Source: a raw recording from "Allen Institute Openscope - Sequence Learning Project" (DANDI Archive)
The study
Head-fixed mice on a wheel passively watch three 2 s natural movie clips (A, B, C) while two-photon microscopy images four visual cortical areas at two depths each. Random-order sessions precede and follow training with fixed A-B-C order. It asks whether cortical neurons come to predict a learned sequence, and whether this is common to several areas.

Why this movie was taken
One excerpt of many, not chosen for its content; random-order session, no earlier training on record. Awake male mouse 683238, 99 days, Cux2-CreERT2;Camk2a-tTA;Ai93, GCaMP6f in upper-layer excitatory neurons (brighter when a cell fires). Anteromedial visual cortex (AM), 171 µm deep, 51 min into session. Left: fluorescence; right: dF/F against each pixel's clip median, 0% black to +80% white; flickering speckle is noise. 142 frames, about 0.42 s apart (4 raw frames averaged), 0-59.32 s; 1.21 µm pixels. Motion-corrected, smoothed; brief events are blurred. Wheel speed about 0 throughout. Onsets (s): A 26.8, 28.9, 36.9, 44.9, 46.9, 52.9; B 2.8, 6.8, 8.8, 16.8, 18.8, 22.8, 24.8, 30.9, 38.9, 50.9; C -1.2, 0.8, 34.9, 42.9, 48.9, 54.9, 56.9, 58.9; grey 4.8, 10.8, 12.8, 14.8, 20.8, 32.9, 40.9.

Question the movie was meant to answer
Which cells, if any, change in brightness, when, and is there any relation to clip or grey-screen onsets?

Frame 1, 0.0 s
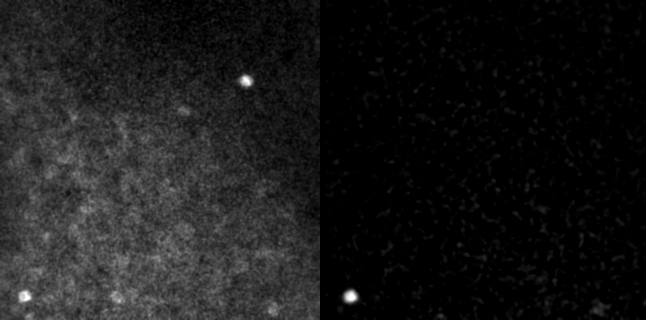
Upper-layer excitatory neurons of area AM, a higher visual area, are filmed here 171 µm down while a still, awake mouse watches short clips. These cells combine visual input with feedback and local input under inhibitory control. When one fires, calcium enters through voltage-gated channels and GCaMP6f brightens within tens to hundreds of milliseconds, fading over roughly a second, so a bright soma reports recent spiking. With clips in random order and no earlier training on record, the experiment probes baseline responses before the mouse could learn to predict A-B-C.

The population is mostly quiet, 1.2 s into a C clip. One soma, at the field's edge within the hazier tissue, stands far above its own median in dF/F, so it is probably firing now or has just fired; a single frame cannot tie that to C. By contrast, the brightest isolated cell, in the dim zone, has no dF/F signal, so its brightness is near its usual level: perhaps heavy indicator expression, chronically high calcium or poor health. A few fainter somata near the active cell's edge of the field show little or no clear rise. The surrounding haze is probably neuropil, dendrites and axons plus out-of-focus cells; the darker zone may lie under a vessel or hold less labelled tissue.

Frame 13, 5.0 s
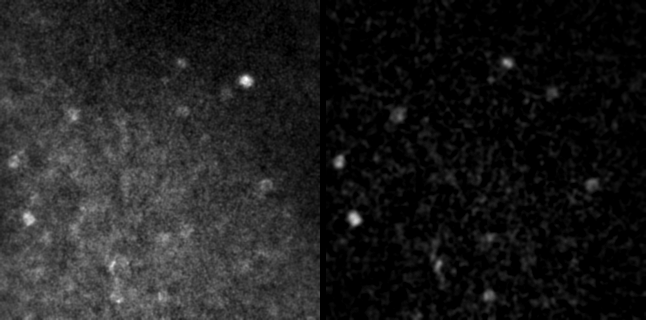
A scattered group of neurons fires almost together as clip B gives way to grey, and some of them start before the clip ends. At 4.6 s, with B still on and the field nearly silent at 4.2 s, an edge soma, an elongated signal beside a ring-shaped soma and one more soma are already rising. By 5.0 s, about 0.2 s after grey onset, at least six sites are above their medians, with a soma beside the isolated bright cell faintly raised too. The elongated signal could be a dendrite or part of the ringed cell's cytoplasm. For the first cells an off response is unlikely, and late B content or a spontaneous burst fits better. For those that join only at 5.0 s, an off response stays possible, though the lag, blurred by averaging, leaves little room for visual delay plus indicator rise.

The cell active at 0.0 s returned to near baseline by 0.8 s, then fired more weakly at 1.7 s, 0.9 s into the second C, and stayed quiet through most of B. That hints at a preference for C, from only two presentations. Early in B (3.4 s), a few cells rose faintly. The isolated bright cell stays steady, supporting high baseline fluorescence rather than a new response.

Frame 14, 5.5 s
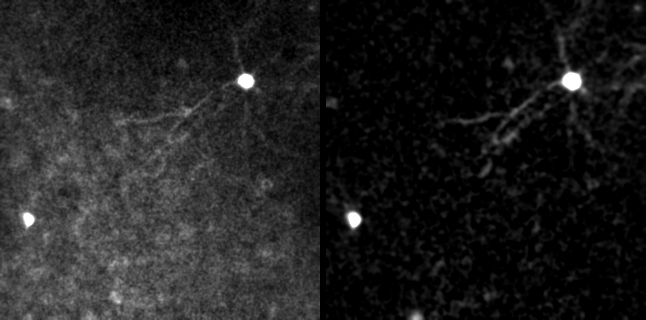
The isolated bright neuron is now firing hard, probably a burst of spikes, about 0.7 s after grey onset. Its soma jumps past the +80% dF/F limit within one frame, and calcium lights several dendrites at once, including a branching one that runs well over 100 µm. The likely mechanism is spikes travelling back from the soma and opening voltage-gated calcium channels along the branches. Local dendritic spikes could add to this, but soma and dendrites brighten within the same averaged frame, so their order is unknown. This excitability argues against my earlier suggestion of poor health; high resting fluorescence still fits.

The synchronous group has split. One soma in the hazier tissue brightens further and another appears at the field's edge, while most others fall back towards baseline, consistent with brief, weaker firing. The big response is late enough to be an off response, but spontaneous bursting remains possible until other grey onsets are compared.

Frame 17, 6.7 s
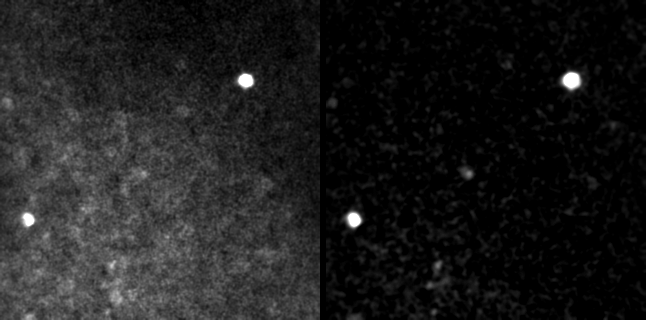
The large neuron's dendrites clear their calcium signal while its soma stays bright. The branches remain lit at 5.9 s, suggesting that firing continued or calcium was still high, but they sink to background by 6.3 s. Thin dendrites have much membrane for their volume, so pumps and exchangers can lower calcium quickly, whereas the soma usually recovers more slowly. Their signal also began far weaker and reached the noise sooner. The soma is still beyond the display limit at 6.7 s, so its decline is mostly hidden and some continued firing is possible. The strongly active soma in the hazier tissue also stays high.

Other neurons take turns during the grey screen: one flashes at 5.9 s and is almost gone at 6.3 s, a second is up at 5.9-6.3 s, and a third appears at 6.3 s and is fading by 6.7 s. This staggering fits ongoing spontaneous activity, though off responses with varied delays remain possible. Clip B has not yet restarted, so it cannot be the cause.

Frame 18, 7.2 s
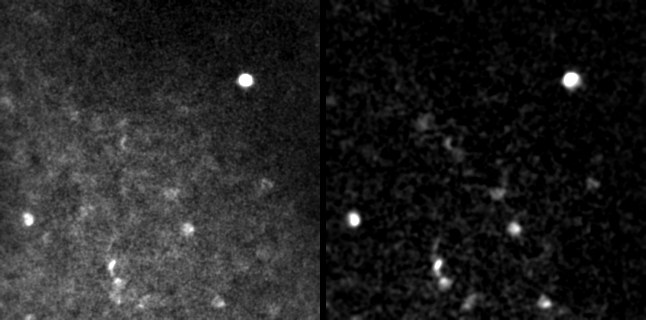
Clip B has just replaced the grey screen, and a new group of neurons fires nearly together. About 0.4 s after onset, at least five sites in the hazier tissue have risen clearly above their medians, with a few fainter ones around them. This delay leaves room for visual latency plus indicator rise, so a visually driven response is more plausible here than for the burst at 5.0 s. B at 2.8 s, which followed C, raised only a few cells faintly. Perhaps the step from grey recruits more neurons, because contrast returns after a rest from adaptation, but chance bursting remains possible.

The strongest new signal is elongated, with a thin process at one end and a rounder soma at the other, so it may be a proximal dendrite of that soma or a separate cell. It was already weakly raised at 6.7 s, so its activity may predate B. The cell fading at 6.7 s is now silent, while the two strongly active neurons stay high and so are not new responses to B.

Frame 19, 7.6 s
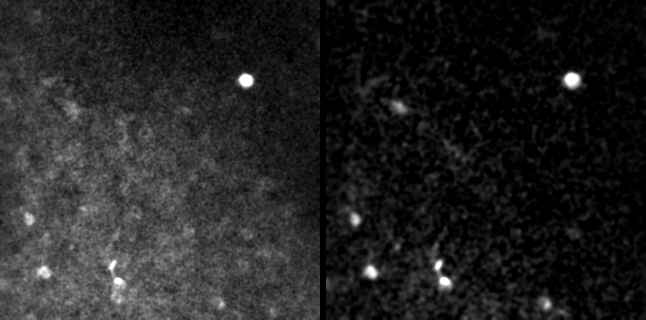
The response about 0.4 s after B onset was brief in most of its cells, and the activity has moved to other neurons. By 7.6 s, 0.8 s into B, a soma that was strongly raised at 7.2 s is back near its median, as are several fainter ones, and one near the field's edge is dimming. Such a fast fall suggests only a few spikes, since GCaMP6f is known to clear quickly after small bursts. Meanwhile a previously silent soma fires strongly, and another site brightens at the border of the dim zone. These later cells may respond to later movie content, or fire spontaneously; B's next repeats can test this.

The elongated signal stays high while the rounder soma beside it strengthens, and a thin bridge joins them. This favours a dendrite and its soma, though two touching cells with different timing remain possible. The long-active soma in the hazier tissue is finally declining, whereas the isolated neuron remains beyond the display limit.

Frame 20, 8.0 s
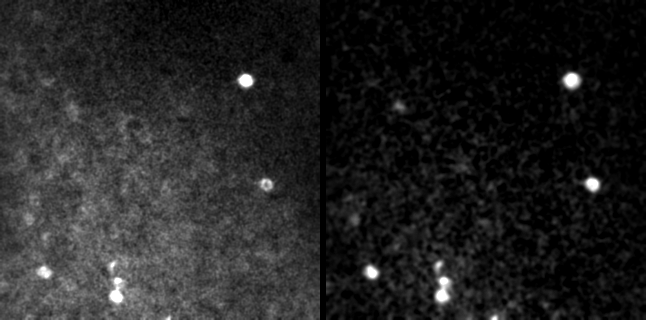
Activity keeps passing from one set of neurons to another as clip B runs, now 1.2 s in. A neuron near the dim zone, weakly raised during the grey screen and quiet again at 7.6 s, jumps to the dF/F limit within one frame, so it probably fired a burst. Its soma is a ring because GCaMP6f is largely kept out of the nucleus, as in a healthy cell. A soma touching the active pair also lights strongly, having been only faint at 7.6 s, and another appears at the field's edge. All rise too late for a simple onset response; a later feature of the movie or spontaneous firing could drive them.

The elongated signal dims while this neighbouring soma brightens, so the new soma is probably a separate cell. Its position in line also leaves open that the earlier signals include its processes.

The long-active soma and the site at the dim-zone border fall towards baseline. The soma that joined at 7.6 s and the isolated neuron stay high, from continued firing or slow calcium clearance.

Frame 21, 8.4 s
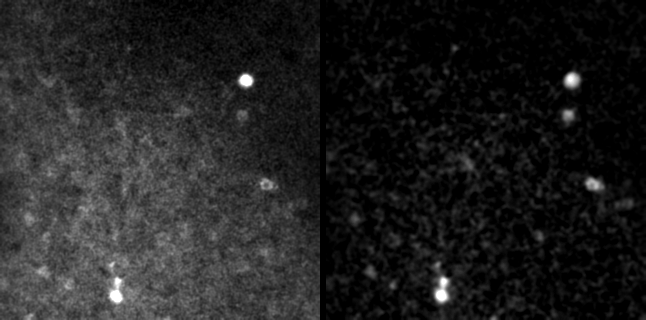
Late in clip B, 1.6 s in, the population is mostly shutting down rather than recruiting. The soma that joined at 7.6 s falls from beyond the dF/F limit to barely above its median within one frame, and the cell at the field's edge goes quiet. So steep a fall means firing stopped, with pumps, exchangers and buffers clearing calcium quickly; a purely local shift in focus is less likely, as other cells stay sharp. The burst in the ringed neuron was also brief: it is already dimmer, with a small lobe beside it that may be a process or a touching cell.

The isolated neuron dips below the display limit in part of its soma, about 3 s after its burst, the first visible sign of recovery. Below it, a silent soma in the dim zone brightens moderately, probably from a few spikes. The touching pair stays high while the elongated signal fades, which strengthens the case that it follows its own time course, as a separate cell or a faster-clearing dendrite.

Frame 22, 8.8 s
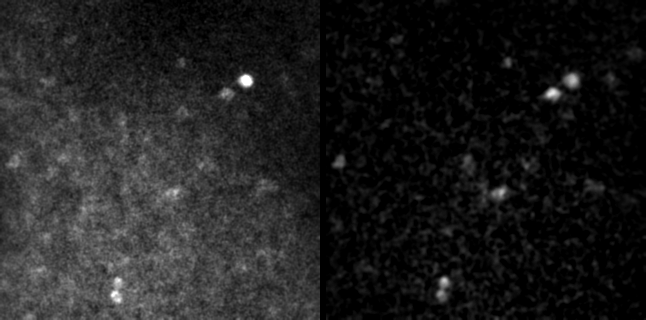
A different set of neurons fires as the first B clip ends and B restarts, so the quieting at 8.4 s was turnover rather than the population shutting down. A soma beside the isolated neuron jumps from silence to a strong signal, with a short taper that may be the base of a dendrite. It rises while the isolated neuron keeps declining, so it is most likely a separate cell. A two-lobed site in the hazier tissue and a soma near the field's edge rise more weakly. This frame falls right at the second B's onset, too early for a response to it; late content of the first B or spontaneous firing is more likely.

The cells active at 8.4 s clear fast: the ringed neuron and the soma below the isolated one are nearly at baseline, which fits short bursts. In the touching pair, the soma that was stronger falls further and is now the weaker in dF/F, supporting two cells with separate firing.

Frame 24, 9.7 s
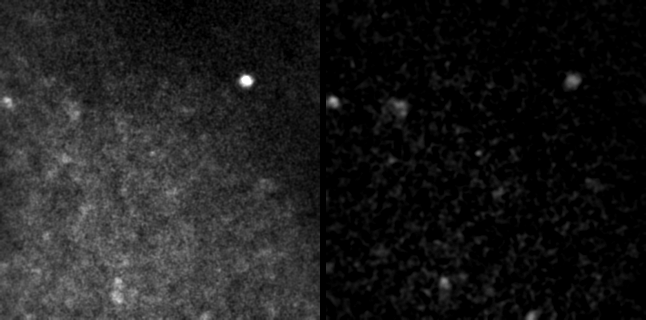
Restarting clip B recruits only a few neurons, and briefly. At 9.3 s, 0.5 s after onset, the ringed neuron that burst at 8.0 s fires again and a soma at the field's edge rises sharply, while the two-lobed site strengthens, most strongly in one rounded soma. The timing allows a visual response, although the two-lobed cell was already rising at 8.8 s. Fewer cells join than after grey to B at 7.2 s, which fits adaptation when B follows itself, but one comparison cannot exclude chance.

By 9.7 s the ringed and two-lobed cells are almost back to their medians, so their firing was probably short. The edge soma remains active, and the broad site at the dim-zone border that brightened at 7.6 s rises again, more weakly. Both times it came 0.8-0.9 s into B, so it may follow a particular moment of the clip. A soma at another edge also brightens. The neuron beside the isolated cell loses its signal entirely, while the isolated cell keeps dimming slowly, about 4 s after its burst, consistent with a larger calcium load or lingering spikes.

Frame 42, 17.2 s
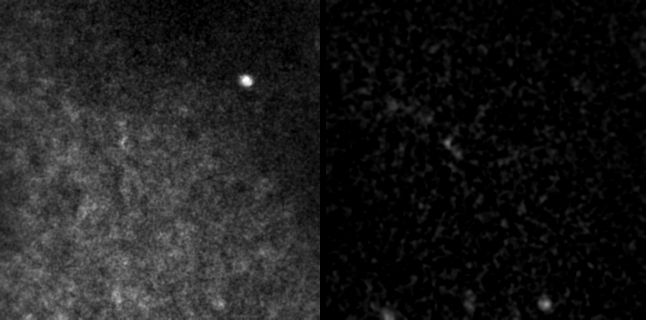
Late clip B activates a group of neurons again, starting before the clip ends, and 6 s of grey then bring sparse, shifting activity. At 10.5 s, 0.3 s before B ends, an edge soma and the elongated signal, both raised at 4.6-5.0 s, are up again together with its neighbouring soma. By 10.9 s a dim-zone soma and the neuron beside the isolated cell, its taper again visible, have joined. That neuron also fired at 8.8 s, when B was followed by B rather than grey, so late B content now explains it better than an off response.

During grey, a few neurons take turns: an edge soma bursts at 11.4 s and again near 13 s, another peaks at 15.6 s, and a soma in the hazier tissue fires at 16.0 s. Much of this is probably spontaneous. At one corner, fine processes, perhaps dendrites of a neuron outside the field, light at 11.4 and 16.4 s, again only in grey. The isolated neuron recovers to near its median by about 14.7 s and shows no new burst after grey began at 10.8 s, which weakens the off-response reading of its firing at 5.5 s.

By 17.2 s, 0.4 s after grey gives way to B, one soma is clearly raised with a few faint sites. That soma and a faint curled process were also raised at 7.2 s, so B's return seems to recruit some of the same sites, more weakly.

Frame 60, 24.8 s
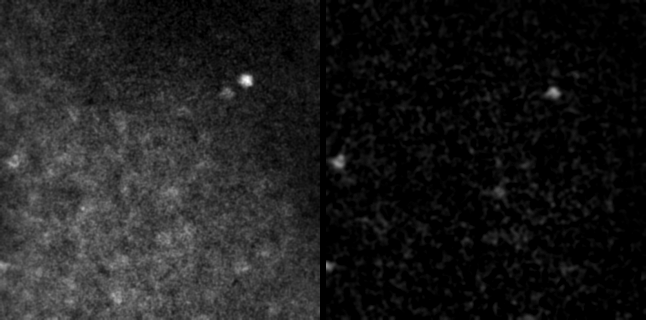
Several neurons now look tied to particular moments of clip B. The neuron beside the isolated cell fires at 20.6 s, 0.2 s before B ends, and at 24.8 s, just as B ends and restarts. With 8.8 and 10.9 s, that makes four similarly timed events, whether B or grey follows, so it probably responds to late B content. At 18.5-18.9 s, around another B's end, it rises only weakly, so its gain varies more than its timing. An edge soma from the late-B group fires at 18.9 and 24.8 s.

Other cells mark different phases. The site at the dim-zone border rises at 17.7, 19.8 and 23.6 s, 0.8-1.0 s into each B, joined at 19.8 and 23.6 s by a soma at the field's edge. The curled process is raised again at 23.1 s, 0.3 s after grey gives way to B. Input matching these cells' visual preferences could drive such staggered firing without learned prediction.

The soma in the hazier tissue that was active from 5.0 to about 8 s fires again in grey: faint at 21.0 s, strong from 21.5 s, maximal at 21.9 s and near its median by 23.6 s. The corner processes light at 21.5 s too. A response to B ending or to grey is therefore possible, although this soma missed the grey at 10.8 s. The isolated neuron remains at its usual level.

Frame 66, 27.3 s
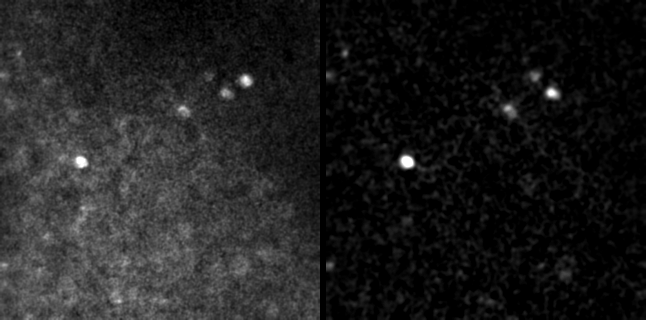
The neuron beside the isolated cell fires its strongest burst yet as clip B ends, supporting a response to late B content. It is nearly quiet by 25.2 s, faintly raised at 26.5 s, 1.7 s into B, and beyond the dF/F limit at 26.9 s. Because the rise begins before A starts, A cannot have triggered it; this cell has now fired near the end of B whether B, grey or A followed. The larger burst may reflect variable excitability, or added drive from the change to A.

Much of this B was quiet. The site at the dim-zone border rises only weakly from 25.7 s, about 0.9 s in, with a moderate signal in the matching edge soma, so the phase I proposed is kept at lower gain. A ring-shaped soma fires at 26.5 s and fades within a second; it also fired at 18.5 s, so both events came 1.7 s into B.

At 27.3 s, 0.5 s into the movie's first A, a soma in the hazier tissue fires hard and two near the dim zone rise moderately. The timing suits a visual response, but the strongest was already faintly active at 26.9 s, so repeats of A must test it.

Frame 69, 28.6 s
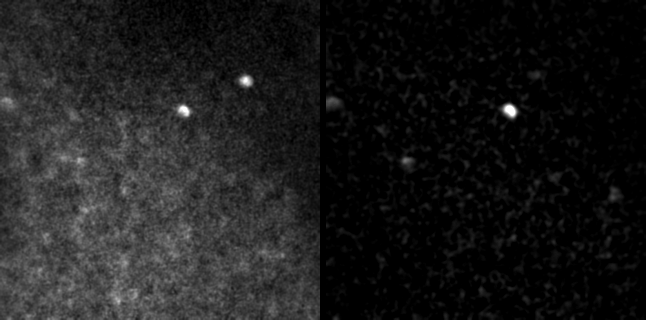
Clip A's second half brings another handover between neurons, with no broad population response. The strong soma in the hazier tissue stays beyond the dF/F limit until 27.8 s, starts to fall at 28.2 s and is only faintly raised at 28.6 s. It probably stopped firing about 1 s into A, and its calcium then cleared within a second. The neuron beside the isolated cell fades to near its median by 28.2 s, so A does not sustain its late-B burst.

One soma near the dim zone, moderately raised at 27.3-27.8 s, jumps past the limit at 28.2 s, 1.4 s into A, with a faint process that may be a dendrite. The step suggests weak firing followed by a burst, driven by later A content or arising spontaneously. The A starting at 28.9 s will test both cells. Two sites at the field's edge flash together at 27.8 s, 1.0 s into A, and vanish by 28.2 s. One is the edge soma that fired about 1 s into B at 19.8 and 23.6 s; brief firing is likelier than residual motion, since the field's sideways shifts stay far below a cell's width.

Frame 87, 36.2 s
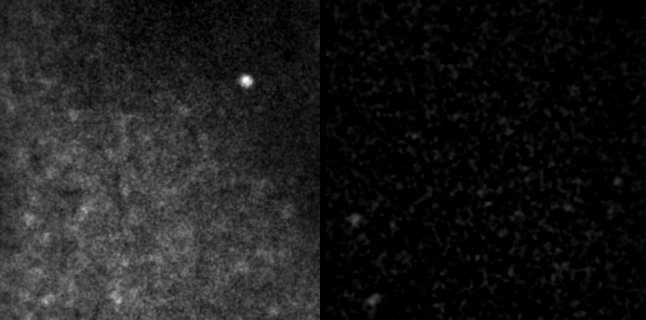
Both neurons suspected of following clip A fire in its repeat. The soma in the hazier tissue is strong at 29.9 s, 1.0 s into the second A, and back near its median by 31.1 s. The soma at the dim-zone border, moderate to weak until 29.9 s, bursts past the dF/F limit at 30.3 s, 1.4 s into A, exactly as at 28.2 s. Matching times in two As suggest drive from the clip's content. A cell at the field's edge is strong at 29.4-29.9 s and again at 31.6-32.4 s, during A and then B, so it is not selective for A. The neuron beside the isolated cell fires at 32.8 s, just before B ends, keeping its late-B timing.

By 33.7 s, 0.8 s into grey, three other neurons are active: one in the dim zone, a weaker ringed soma and the hazier-tissue soma that also fired in grey at 5.0 and 21.5 s. That last cell stays at the limit to 34.5 s, and the corner processes light at 34.5-34.9 s, so both again fire after B gives way to grey. An off response or a preference for grey now looks likelier than chance.

In C, activity is weak, but two somata rise at 35.8 s, 0.9 s in. One is the edge soma active during C at 0.0 and 1.7 s, which keeps its possible C preference open.

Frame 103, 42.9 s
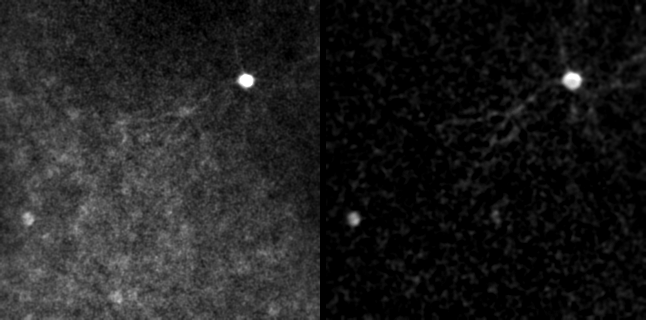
The third clip A brings back the two neurons already suspected of following it, which strengthens the case for content-driven responses. At 38.3 s, 1.4 s into A, the soma at the dim-zone border is beyond the dF/F limit and the one in the hazier tissue, faint at 37.4 s, is strong; both are near their medians by 39.5 s. The border cell has now burst 1.4 s into all three As. An edge soma fires at 39.1 s, just after A ends, as it did at 29.0 s. The neuron beside the isolated cell fires again at 40.8 s, just before B ends, adding to its late-B record.

Late in the following grey, the hazier-tissue soma and the corner processes light at 42.5 s, about 1.6 s in, later than in earlier greys. By 42.9 s the isolated neuron has burst again, with calcium in branching dendrites on several sides. It was at its usual level at 42.5 s, so the burst came about 2 s into grey, right at C's onset. Little time is left for a response to C, and its first burst came only 0.7 s into grey, so spontaneous bursting looks likelier than a fixed off response.

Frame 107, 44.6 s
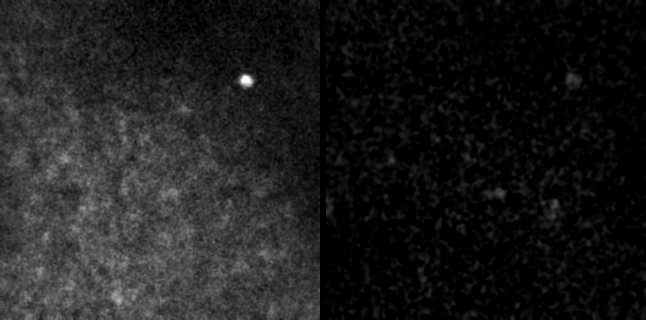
The isolated neuron clears its second burst sooner than its first, mainly because it spends far less time at high calcium. Its dendrites fall to background by 43.3 s; the soma is just below the dF/F limit then, clearly weaker by 43.8 s and only faint by 44.6 s. After the burst at 5.5 s the soma stayed at the limit for almost 3 s. Once below the limit, the two declines differ less: the signal falls with a time constant of about 1 s now and about 1.5 s then, followed by a longer tail. The first burst therefore probably involved more spikes or continued firing, while this one was short and pumps and exchangers cleared it with little further calcium entry.

Clip C drives no strong shared response. The hazier-tissue soma, already active before C's onset, fades by 44.2 s. Others rise only weakly: a soma with a thin process and two other sites at 43.3 s, about 0.4 s into C, one more at 43.8 s, and two faint sites at 44.6 s. The edge soma that fired in the first Cs stays silent here. With the weak activity at 36.2 s, this suggests few sampled cells prefer C, although deeper or unlabelled neurons might.

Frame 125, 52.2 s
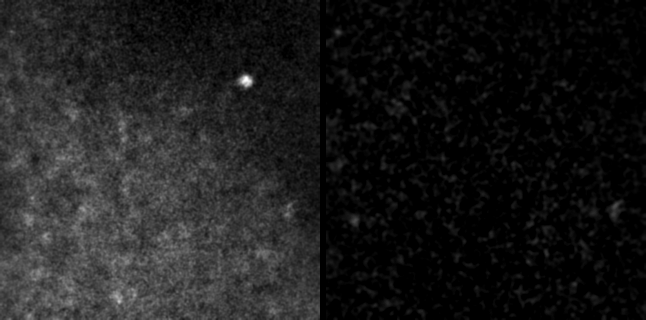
The neuron at the dim-zone border fires in both of these clip As, making it the strongest candidate for a response to specific A content. It rises moderately at 46.3 s, 1.4 s into the first, and is nearly back to its median by 46.7 s. In the second it is already strong at 47.5 s, 0.6 s in, and stays at the dF/F limit from 48.0 to 48.8 s, with a short process that may be the base of a dendrite. It also burst 1.4 s into the earlier As (28.2, 30.3 and 38.3 s), so input near that moment of the clip probably drives it, while its strength and start vary. It has nearly cleared by 49.6 s.

The hazier-tissue candidate responds only weakly to both As, near 45.9 s and from 47.5 s. Its response has faded with repetition, through adaptation or plain variability. Clip C again brings only weak activity, with near silence by 50.9 s as B begins. At 51.7 s, 0.8 s into B, the broad site at the dim-zone border rises on schedule and an edge soma fires; by 52.2 s only faint edge sites remain, and the late-B cell's usual window has not arrived. The isolated neuron flares modestly at 45.0 s, probably from a few spikes, and is back near its median by 47.1 s.

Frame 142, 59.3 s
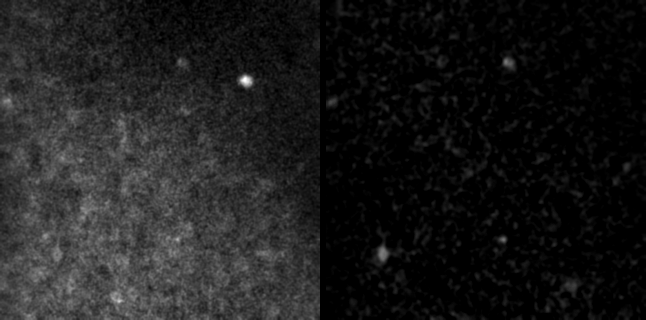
The neuron at the dim-zone border bursts in the last clip A at the same moment as before. It is silent at 53.4 s, beyond the dF/F limit at 54.3 s, 1.4 s into A, already declining at 54.7 s and nearly cleared by 55.5 s. It has therefore fired about 1.4 s into all six As, strong support for drive by specific A content. A soma at the field's edge starts at 54.7 s and peaks at 55.1 s, around A's end as at 29.0 and 39.1 s, though it also fires at other times. Earlier, as B ended near 53.0 s, the neuron beside the isolated cell rose only barely, so its late-B response was weak this time.

Three consecutive Cs recruit no large group, but they bring back two candidates. The edge soma that fired in C at 0.0, 1.7 and 35.8 s fires again at 58.1 s, 1.2 s into C, and was silent in several other Cs. At 59.3 s, 0.4 s into the last C, a soma with a thin process is moderately raised; it was also up weakly at 55.1 and 57.2 s, 0.2-0.3 s into the two preceding Cs. That suggests a small, variable response to C's start. A dim-zone soma also rises at 59.3 s, perhaps spontaneously. Between these events the population is almost silent, as at 56.8 s, and the isolated neuron stays near its usual level. Content-linked firing by a few cells fits better than a shared onset response; learned prediction is not needed.

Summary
Upper-layer excitatory neurons in AM combine visual, feedback and local input. Spikes let calcium into the soma, and GCaMP6f reports it until pumps and exchangers clear the calcium. In this still mouse, firing was sparse and passed between small groups of neurons, many of them tied to moments of a clip. One neuron at the dim-zone border fired 1.4 s into all six As (28.2, 30.3, 38.3, 46.3, 48.4 and 54.3 s). A hazier-tissue neuron fired about 1 s into the first three As and then only weakly. The neuron beside the isolated cell rose around the end of every B, strongly at 8.8, 10.9, 20.6, 24.8, 26.9, 32.8 and 40.8 s and weakly near 5.0, 18.9 and 53.0 s. A broad border site rose 0.6-1.1 s into every B. C engaged few cells. One soma in the hazier tissue, and fine processes at a corner, fired mainly in grey. The isolated bright neuron burst at 5.5 and 42.9 s, with calcium filling its dendrites. Its soma stayed near the display limit for almost 3 s after the first burst but was faint by 44.6 s after the second.

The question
The movie answers much of this. Many separate neurons brighten, mostly for under two seconds, and firing follows particular moments within clips more than onsets. Of 55 active sites, about 11 were timed to A and 11 to B more closely than time-shifted traces allow, against about one per clip expected by chance. For C the count was only two or three, but one edge soma fired only around C (0.0, 1.7, 35.8 and 58.1 s) and a soma with a thin process rose weakly 0.2-0.4 s into five Cs. No strong shared response to onsets appeared; a few sites rose together 0.3-0.4 s after grey gave way to B (7.2, 17.2, 23.1 s). After B gave way to grey, the hazier-tissue soma fired in four of five cases, missing 10.8 s, and the corner processes in all five. Every grey period began after B, so an off response to B and a preference for grey cannot be separated. One minute gives few repeats per clip, and it cannot test learned prediction.

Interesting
First, different neurons fire at different times within the same clip, so together they cover much of A and B, with stable timing but variable strength. In other work, V1 neurons answer repeated movies with brief, well-timed episodes of variable gain [PMC8397750], and most visual-area neurons, including AM-PM, are tuned to movie segments, a tuning that persists in immobile mice [PMC10619982]. I am confident in the timing but unsure which features drive it. Presenting segments alone, reversed or after different starts would separate features from accumulated input.

Second, the isolated neuron combines high resting fluorescence with rare bursts that invade its dendrites. It could have strong indicator expression, altered calcium handling or unusual excitability. The bursts are clear, the explanation uncertain. Its differing recoveries suggest variable spike number; targeted electrophysiology with imaging, plus a structural marker for expression, would test this.

Third, some cells fire mainly in grey, 0.2-1.6 s after B ends. An off response, release from inhibition or spontaneous activity that the clips suppress could explain it. Confidence is moderate in the pattern and low in the cause; grey after A and C, and long grey periods, would help. The group rises near B's end (5.0 and 10.9 s) began before the clip ended and so probably reflect late-B drive. Epileptiform events occur in some Ai93 crosses, including one of seven mice of a Cux2 cross like this one [PMC5604087]; these sparse, clip-timed events do not suggest it, but field potentials could check.

